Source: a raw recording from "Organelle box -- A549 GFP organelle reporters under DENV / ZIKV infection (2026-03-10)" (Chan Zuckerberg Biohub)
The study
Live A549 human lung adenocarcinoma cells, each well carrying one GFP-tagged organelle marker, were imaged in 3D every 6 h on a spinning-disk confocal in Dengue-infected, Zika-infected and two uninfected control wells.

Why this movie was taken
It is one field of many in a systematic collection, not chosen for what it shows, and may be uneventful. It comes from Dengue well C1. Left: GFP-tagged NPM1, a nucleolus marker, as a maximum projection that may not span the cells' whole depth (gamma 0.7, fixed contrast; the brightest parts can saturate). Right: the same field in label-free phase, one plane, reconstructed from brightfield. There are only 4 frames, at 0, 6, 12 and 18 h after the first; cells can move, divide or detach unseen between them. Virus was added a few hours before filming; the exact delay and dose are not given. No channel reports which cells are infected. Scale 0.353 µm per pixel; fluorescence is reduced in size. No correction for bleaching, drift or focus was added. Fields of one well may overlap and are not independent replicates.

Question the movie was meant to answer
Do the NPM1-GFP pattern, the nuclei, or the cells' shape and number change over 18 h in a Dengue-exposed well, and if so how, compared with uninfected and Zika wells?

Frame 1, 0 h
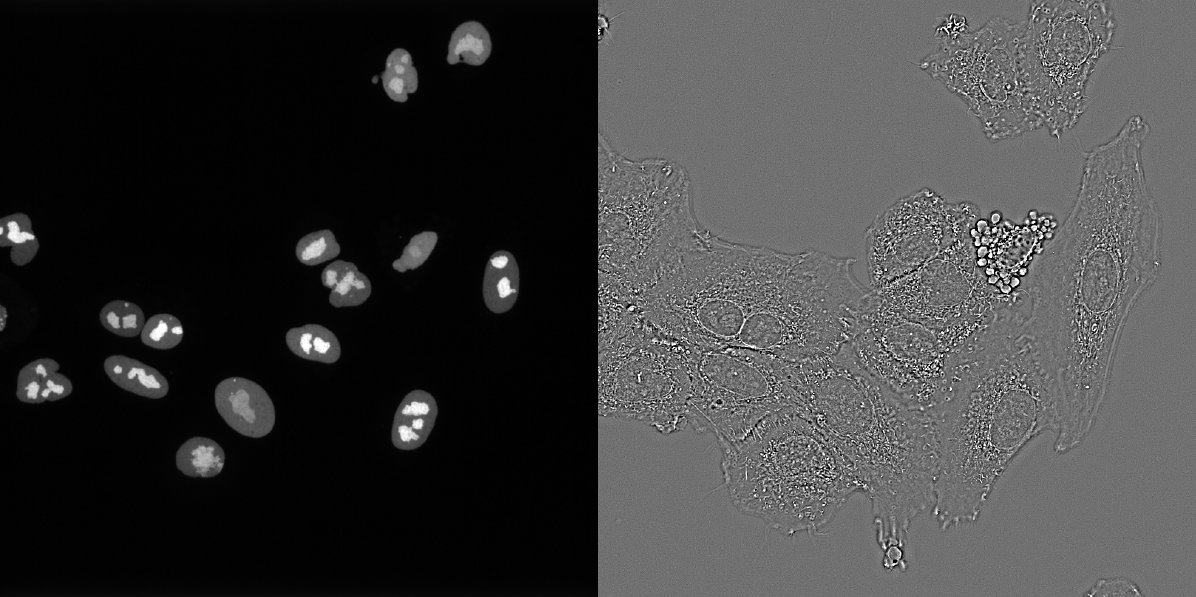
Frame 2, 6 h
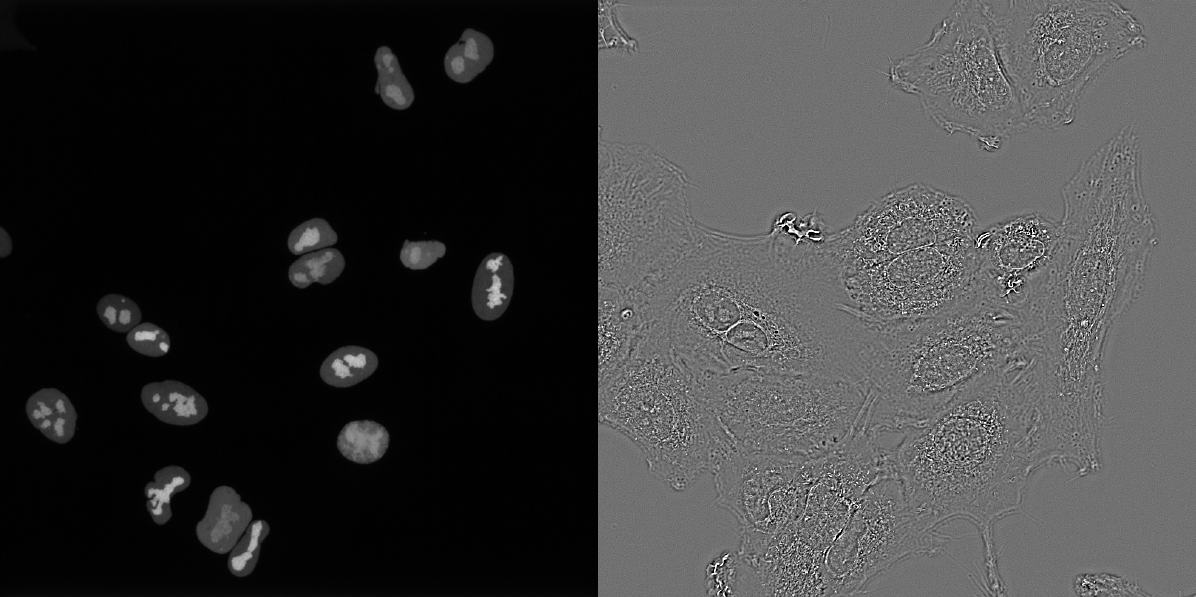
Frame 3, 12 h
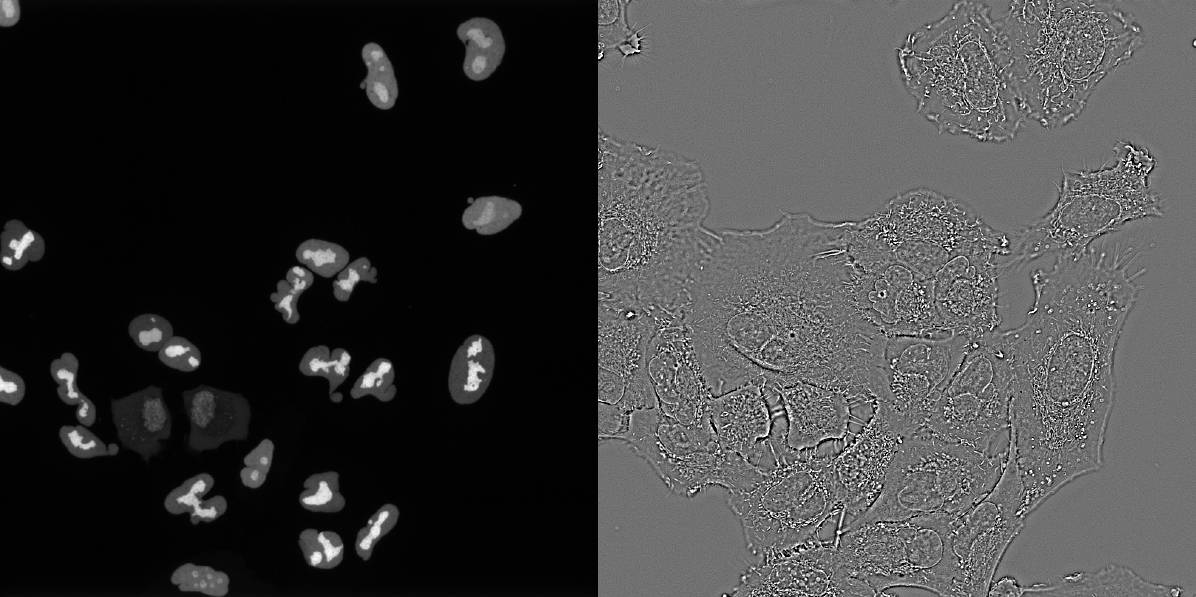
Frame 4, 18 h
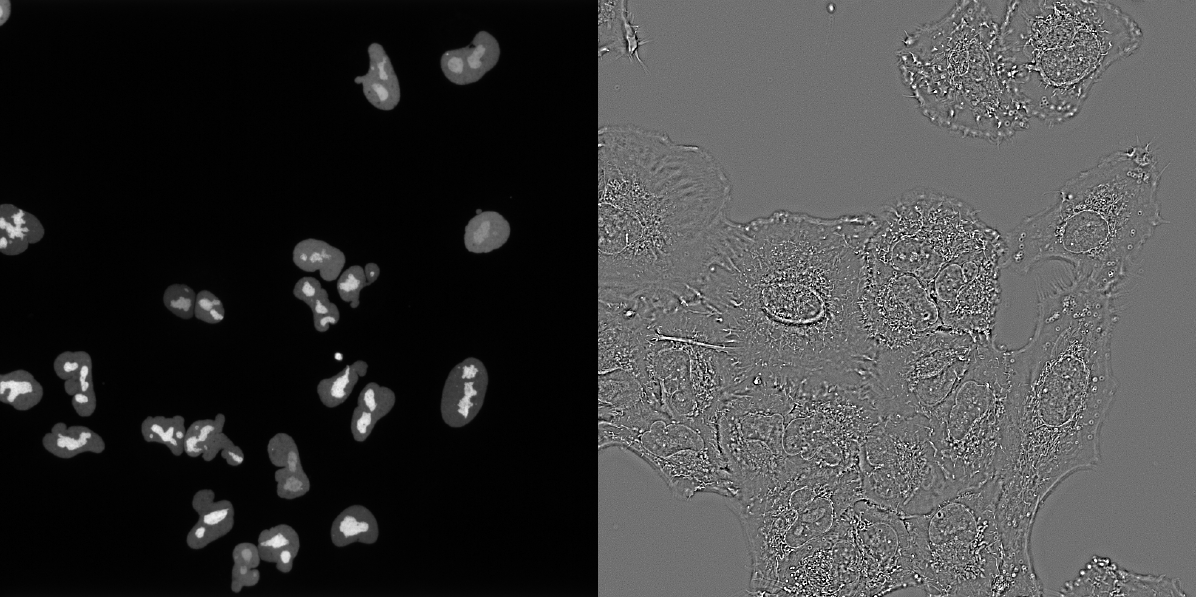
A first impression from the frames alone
Deep nuclear lobing becomes common in post-mitotic cells, persists for at least 6 h, and distant lobes carry their own NPM1 bodies. Seen: few nuclei are deeply lobed at 0 h, whereas many are at 12 and 18 h, some joined by thin necks. Several lobes contain a nucleolar patch or spot. The notes count about 1 in 13 at 0 h, about a third later, and about 3 in 96 in three uninfected fields. Known: nucleoli form at rDNA arrays, so a solid nucleolar patch in a lobe suggests rDNA-bearing chromatin there and not just an envelope herniation. Inference: whole chromosome territories may be partitioned into lobes. Dengue, light exposure, crowding or variation between fields could each be responsible.

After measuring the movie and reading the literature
Newly divided cells in dengue well have lobed nuclei
In one dengue-exposed field, 11 of 12 nuclei that formed after a cell divided were lobed, against 2 of 12 in three uninfected fields, but with one well per virus and no infection marker dengue cannot be named as the cause.

What is missing comes first. Nothing marks infected cells, DNA is not imaged, there is one well per virus, and divisions fall between frames 6 h apart. Cause and mechanism are untested here.

A nucleus is dismantled and rebuilt at each division. In this dengue-exposed field many rebuilt nuclei are lobed. None of 14 nuclei had solidity below 0.93 at 0 h, against 11 of 18 at 12 h and 12 of 20 at 18 h; at a stricter cutoff about a third are lobed, as the first reader said. Single-plane phase shows the same outlines for several of them, so projection or display is unlikely to explain the effect, though it may merge some lobes with micronuclei.

The link to division is largely supported. Of nuclei I judged to be settled daughters, 11 of 12 were lobed in the main movie and 6 of 10 in a second field of the well, against 2 of 12 in three uninfected fields. At the stricter cutoff it is 8 of 12, 4 of 10 and 2 of 12. Undivided neighbours mostly stayed round, and one pair seen just after division was lobed 6 h later. Against this, two undivided-looking cells grew more lobed. Lineages were drawn by eye and unblinded.

Lobes last at least 6 h in 6 of 8 followed daughters, while most become rounder. This is not special to dengue: two of six lobed control nuclei also stayed lobed over 6 h, and the second dengue field had three early lobed nuclei that rounded up.

The nucleolus argument fails. Large lobes usually hold NPM1 (19 of 21), but so do 82-96% of random slices of similar size from smooth nuclei, and small lobes match small slices. Partitioning of chromosome territories gains no support.

Virus remains possible. Both virus wells exceed controls at 12-18 h, and crowding does not account for it. But outside the main movie dengue (10/40) does not exceed Zika (9/33), and the second dengue field began with 3 of 12 lobed. A well, clone or field difference is at least as likely.

The record reports no result. The nearest opened paper shows dengue-2 causing multipolar spindles in HeLa; mitotic stress is known to misshape nuclei at mitotic exit, and dengue NS4A binds ANKLE2, an envelope-reassembly factor. What may be new is only the live passage from division to a lobed interphase nucleus. Blinded scoring of all 8 dengue, 16 Zika and 32 control fields, then replicate wells with DNA, lamin and viral antigen, would decide.

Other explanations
1. Well, clone or field difference, not virus (about 50% for the excess). For: one well per virus, DENV_14 3/12 lobed at 0 h, lobed cells in families. Against: no rise in three control fields from two wells.
2. More divisions in the main field. Contributes, since lobing follows division; alone about 10%. Against: control daughters are lobed in 2/12 only (small n).
3. Crowding (about 10%). For: crowding and solidity correlate weakly in 11 of 12 field-frames, up to 0.64. Against: in the sparsest class 15/45 dengue, 6/25 Zika and 0/78 uninfected nuclei are lobed.
4. Light damage (about 5% alone). Same stated imaging; controls do not rise.
5. Projection or mask artefact (<5% for the main effect). A maximum projection can hide a gap between a lobe and a micronucleus or merge overlapping nuclei, and can show a nucleolus above or below a lobe as inside it. It should do so in all wells. Single-plane phase shows several of the same outlines, but no raw stack was available.
6. Apoptotic fragmentation (<10%). Fits some Zika objects; main-movie cells stay spread with intact nucleoli.

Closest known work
Nearest: PMC5303270 (opened, passages): Zika and dengue-2 raise centriolar foci and cause multipolar spindles in HeLa. Same: flavivirus and faulty mitosis. Differs: spindles, not daughter nuclear shape, in the passages read.
PMC6548778 (opened, passages): peroxide during mitosis disturbs envelope reassembly and misshapes nuclei. Same: defect arises at mitotic exit. Differs: no virus.
PMC11796389 (opened, passages): NS4A of dengue and others binds ANKLE2. Differs: replication study; no nuclear shape in the passages read.
PMC11103583 (abstract): ANKLE2 regulates envelope reassembly; dysfunction gives abnormal nuclei.
PMC11379398 (abstract and reference list): Ankle2 loss, reassembly defects in Drosophila.
PMC5180086 (abstract): Zika mitotic abnormalities in neural progenitors.
PMC9640912 (opened, passages), PMC10754076 (abstract): live flavivirus ER remodelling; no nuclear lobing in what was read.
Left as new: only following daughters live into lobed interphase nuclei in a flavivirus-exposed well, cause unproven.

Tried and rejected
First automatic count merged sisters and included mitotic cytoplasm; replaced by curated masks. Daughter counts recomputed without early-G1 nuclei. rDNA/territory argument rejected by the random-cap null. Persistence as dengue-specific rejected: two control nuclei stayed lobed 6 h. Crowding alone rejected (only ranking of distances matters, pixel size there was assumed). Per-nucleus Fisher values (such as 13/41 vs 0/48) are not relied on: sisters, repeated frames, one well. By field, medians of the three virus fields (0.915, 0.960, 0.960) lie below the three controls (0.971-0.972), but three against three is weak.

